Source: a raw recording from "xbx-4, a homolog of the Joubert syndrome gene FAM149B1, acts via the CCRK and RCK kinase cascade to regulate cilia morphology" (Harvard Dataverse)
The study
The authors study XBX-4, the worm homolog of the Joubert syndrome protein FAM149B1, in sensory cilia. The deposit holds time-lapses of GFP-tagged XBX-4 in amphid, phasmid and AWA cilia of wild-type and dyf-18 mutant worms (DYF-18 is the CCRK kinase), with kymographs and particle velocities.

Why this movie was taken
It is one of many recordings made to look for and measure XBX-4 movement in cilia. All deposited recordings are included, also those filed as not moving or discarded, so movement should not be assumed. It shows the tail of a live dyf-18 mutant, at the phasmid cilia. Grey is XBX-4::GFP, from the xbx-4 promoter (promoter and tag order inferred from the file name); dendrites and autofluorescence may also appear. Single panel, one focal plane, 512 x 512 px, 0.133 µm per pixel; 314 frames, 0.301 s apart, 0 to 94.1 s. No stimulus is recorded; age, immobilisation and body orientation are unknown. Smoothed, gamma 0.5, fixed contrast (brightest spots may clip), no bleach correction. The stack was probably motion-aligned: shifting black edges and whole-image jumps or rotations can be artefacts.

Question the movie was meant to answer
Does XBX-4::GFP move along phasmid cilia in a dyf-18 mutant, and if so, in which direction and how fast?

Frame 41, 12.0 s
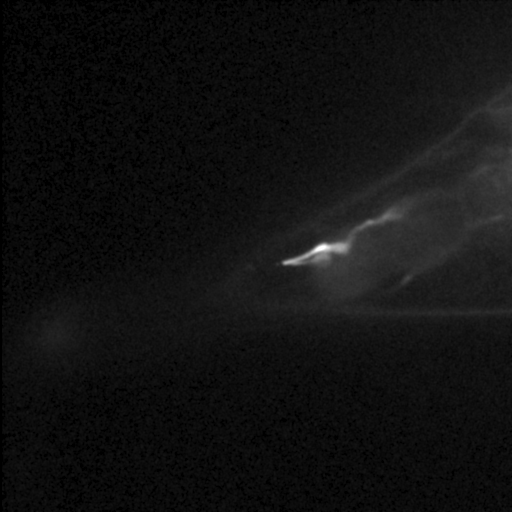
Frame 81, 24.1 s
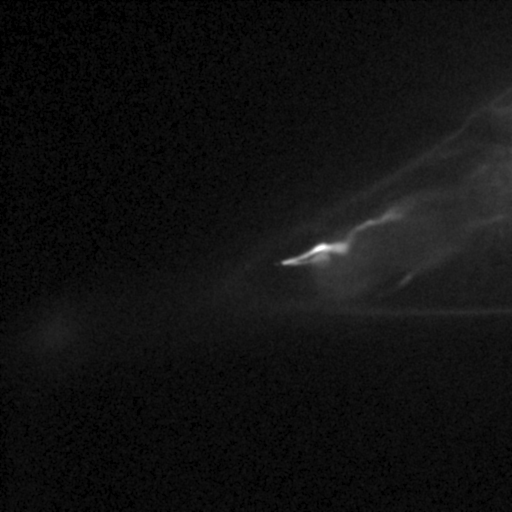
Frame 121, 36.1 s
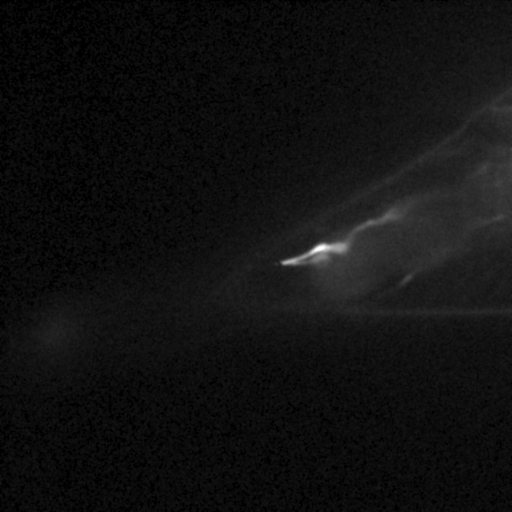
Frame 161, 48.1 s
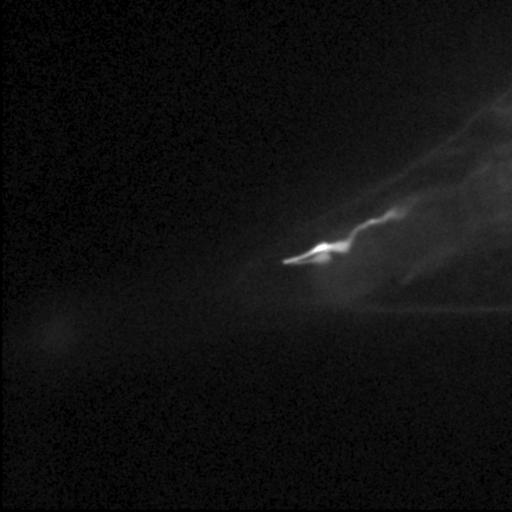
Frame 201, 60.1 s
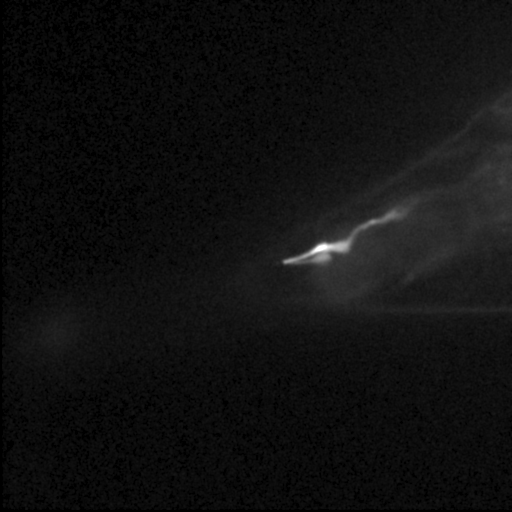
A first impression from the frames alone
XBX-4 trains run only tipward in a dyf-18 mutant, yet the tip does not fill. Per the notes, five clear trains leave the bright swelling near 9, 23, 32, 62 and 79 s and pass shaft points in order toward the tip at about 0.7 to 0.4 µm/s. No base-directed train was found and tip signal does not climb. Anterograde intraflagellar transport is the best explanation and shows that DYF-18 is not strictly required for XBX-4 to ride. The apparent one-way pattern is a lead: XBX-4 may leave trains at or before the tip and diffuse back, or return in trains too dim to see. Each train adds only about 10-15% to the static signal, so the movement is not evident in single frames.

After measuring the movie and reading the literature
Joubert-related protein rides mostly tipward without its kinase
In tail cilia of four worms lacking the kinase DYF-18, small pulses of the Joubert syndrome-related protein XBX-4 travel mostly towards the cilium tip at about 0.2-0.6 µm/s, while return pulses are fewer and fainter rather than proven absent.

Three limits come first. There is no transport marker, no bleaching or single-molecule test of what happens at the tip, and no informative wild-type comparison, so cause and mechanism are untested.

XBX-4 is the worm counterpart of FAM149B1, a Joubert syndrome protein that acts with the kinases DYF-18 (CCRK) and DYF-5. The first reader saw XBX-4::GFP pulses running only tipward in a phasmid cilium of a dyf-18 mutant.

The pulses are real. The kymograph shows ordered tipward streaks, with five times more tipward than baseward energy at 0.5 µm/s. Eleven were detected in 94 s, each adding roughly 5-15%. They are present in the deposited pixels without my re-registration and absent from five paths beside the cilium. The fainter lower cilium in the same movie, however, shows no direction preference.

In this movie the lack of bright returns holds. The single baseward candidate is a focus or brightness step. Artificial returns of 10-12% were found 90-100% of the time, but those of 5% or less were mostly missed.

Across four dyf-18 movies, 31 detections ran tipward and 10 baseward, one of the latter being the step. Above the height of that step event, 13 of 13 were tipward, a cut chosen afterwards. Baseward detections occur in all three sister movies. Those in 151, at 0.3-0.4 µm/s, exceed what tipward trains plus noise would give and are probable returns; those in 187 are near threshold. So the bias repeats in 4 of 4 movies, but strictly one-way travel does not.

Two wild-type movies gave no clear trains, yet dim trains at normal speed would have been missed. No genotype effect can be claimed.

A steady tip is weak evidence for early release. Trains deliver little, focus and bleaching alter the tip, and any balanced cargo keeps a steady tip.

The best explanation is slow anterograde intraflagellar transport of a small fraction of XBX-4. Published worm speeds are 0.75-0.8 µm/s (middle), 1.2 µm/s (distal) and 0.55 µm/s with kinesin-II alone; loss of DYF-5 is reported to slow transport both ways. The sister movies' 0.2-0.3 µm/s is slower than all three values.

The record says the authors measured XBX-4 movement and velocity in wild type and dyf-18. Their paper could not be opened. The nearest paper opened shows a related kinase mostly stationary, with a few particles riding in both directions. What may be new is the tipward bias and slow speed of XBX-4 in these four animals, a modest addition.

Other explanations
1. Returns exist but are too dim or spread out (about 70% as the reason for the apparent one-way pattern). For: peaks of 5% or less are mostly missed; baseward detections in all three sister movies. Against: none in main after excluding the step.
2. XBX-4 leaves trains at or before the tip and diffuses back as its main return (about 15%). For: no bright returns, no tip filling. Against: streaks in 151; a steady tip is expected for any balanced cargo. No FRAP or tracking.
3. Loss of DYF-18 blocks turnaround or retrograde loading (about 10%). For: CCRK/RCK kinases are implicated in turnaround and retrograde trafficking (PMC12237634; PMC8500422 abstract). Against: no tip accumulation in main, no usable wild-type return to compare.
4. Alignment, drift, focus or movement (under 3% for the tipward streaks). For: sub-pixel jumps, step at frame 136. Against: deposited pixels agree, off-cilium paths flat. It explains the only main-movie baseward candidate.
5. Wrong polarity, a fold or an overlapping second cilium. Tip assignment rests on dendrite-swelling-shaft anatomy, not a marker. Overlap could produce the 151 baseward streaks (not excluded).

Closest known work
NEAREST OPENED: PMC6682161, Tetrahymena LF4A-GFP, an RCK kinase: mostly stationary in cilia, a few particles moving at IFT speed in either direction or diffusing; cites similar movement of MOK, ICK and C. elegans DYF-5, and slowing of IFT both ways on loss of DYF-5. Same: a moving minority over a static pool, in a related pathway. Differs: different protein and organism, both directions seen. LEFT AS POSSIBLY NEW: the strong tipward bias and slow speed of XBX-4 in four dyf-18 movies, unless the unopened source paper reports it.
Source paper Maurya and Sengupta 2021, PMC8692433: tried, not open.
PMC3112216 (opened): C. elegans IFT speeds, anterograde 0.75-0.8 middle and 1.2 distal, retrograde about 1.1-1.35 µm/s. Same system and method; dynein light chains instead of XBX-4, both directions measured.
PMC11043347 (opened): kinesin-II, OSM-3, dynein and tubulin entering phasmid cilia on anterograde trains; kinesin-II detaches and diffuses. Same cilia; not XBX-4 or dyf-18.
PMC5662288 (abstract only): Chlamydomonas kinesin-II leaves trains at the tip and diffuses, a precedent for one-way riding.
PMC12237634 (opened): review citing Mul et al. 2025 on DYF-5 and train turnaround. That paper (PMC12086565) and Burghoorn 2007 (PMC1855366) could not be opened.
PMC9391949, PMC13126320 (opened): XBX-4/DYF-18/DYF-5 pathway and behaviour; passages read hold no XBX-4 transport data.
PMC8500422 (abstract only): human CCRK and retrograde trafficking.

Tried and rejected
1. Baseward event at 40.9 s in main: coincides with the step at frame 136 and vanishes when the step is excluded.
2. Shuffle threshold as proof of movement: rejected as too lenient. Wild-type distal shafts also exceed it in both directions (wt_221b +0.80 µm/s E 4.3e-4, -1.25 µm/s E 2.7e-4; wt_215 baseward above tipward) without visible trains; tip-edge jitter is likely.
3. Long-distance pairwise lags gave negative speeds at r = 0.23-0.29, probably because successive trains alias; short segments were used.
4. A genotype effect: rejected. wt_221 has no detections; wt_215 has three tipward and one baseward (height at most 0.044). Injected 10% trains are found at 97-100% at 0.5 µm/s and 70-90% at 1.0 µm/s, but 6% trains at 1.0 µm/s at only 10-53%.
5. Tip non-filling as evidence of release: non-discriminating.
6. My first draft called 187 clearly free of baseward events: wrong, a check lists four at 0.035-0.038, near the cutoff.
7. Simulated data had a smaller SD than real data (0.044 against 0.059), so its 95% level is lenient towards calling returns; the 151 streaks are probable, not proven. The simulation was not run for 187.
8. Could processing create it? The movie is one focal plane, without projection. The 5-pixel path average and the high-pass can shape streaks and add dark flanks, but streaks are faintly visible in the undetrended kymographs, and the same steps off-cilium or on the lower cilium produce no tipward bias. The authors' own alignment cannot be undone. Gamma was inverted by squaring.

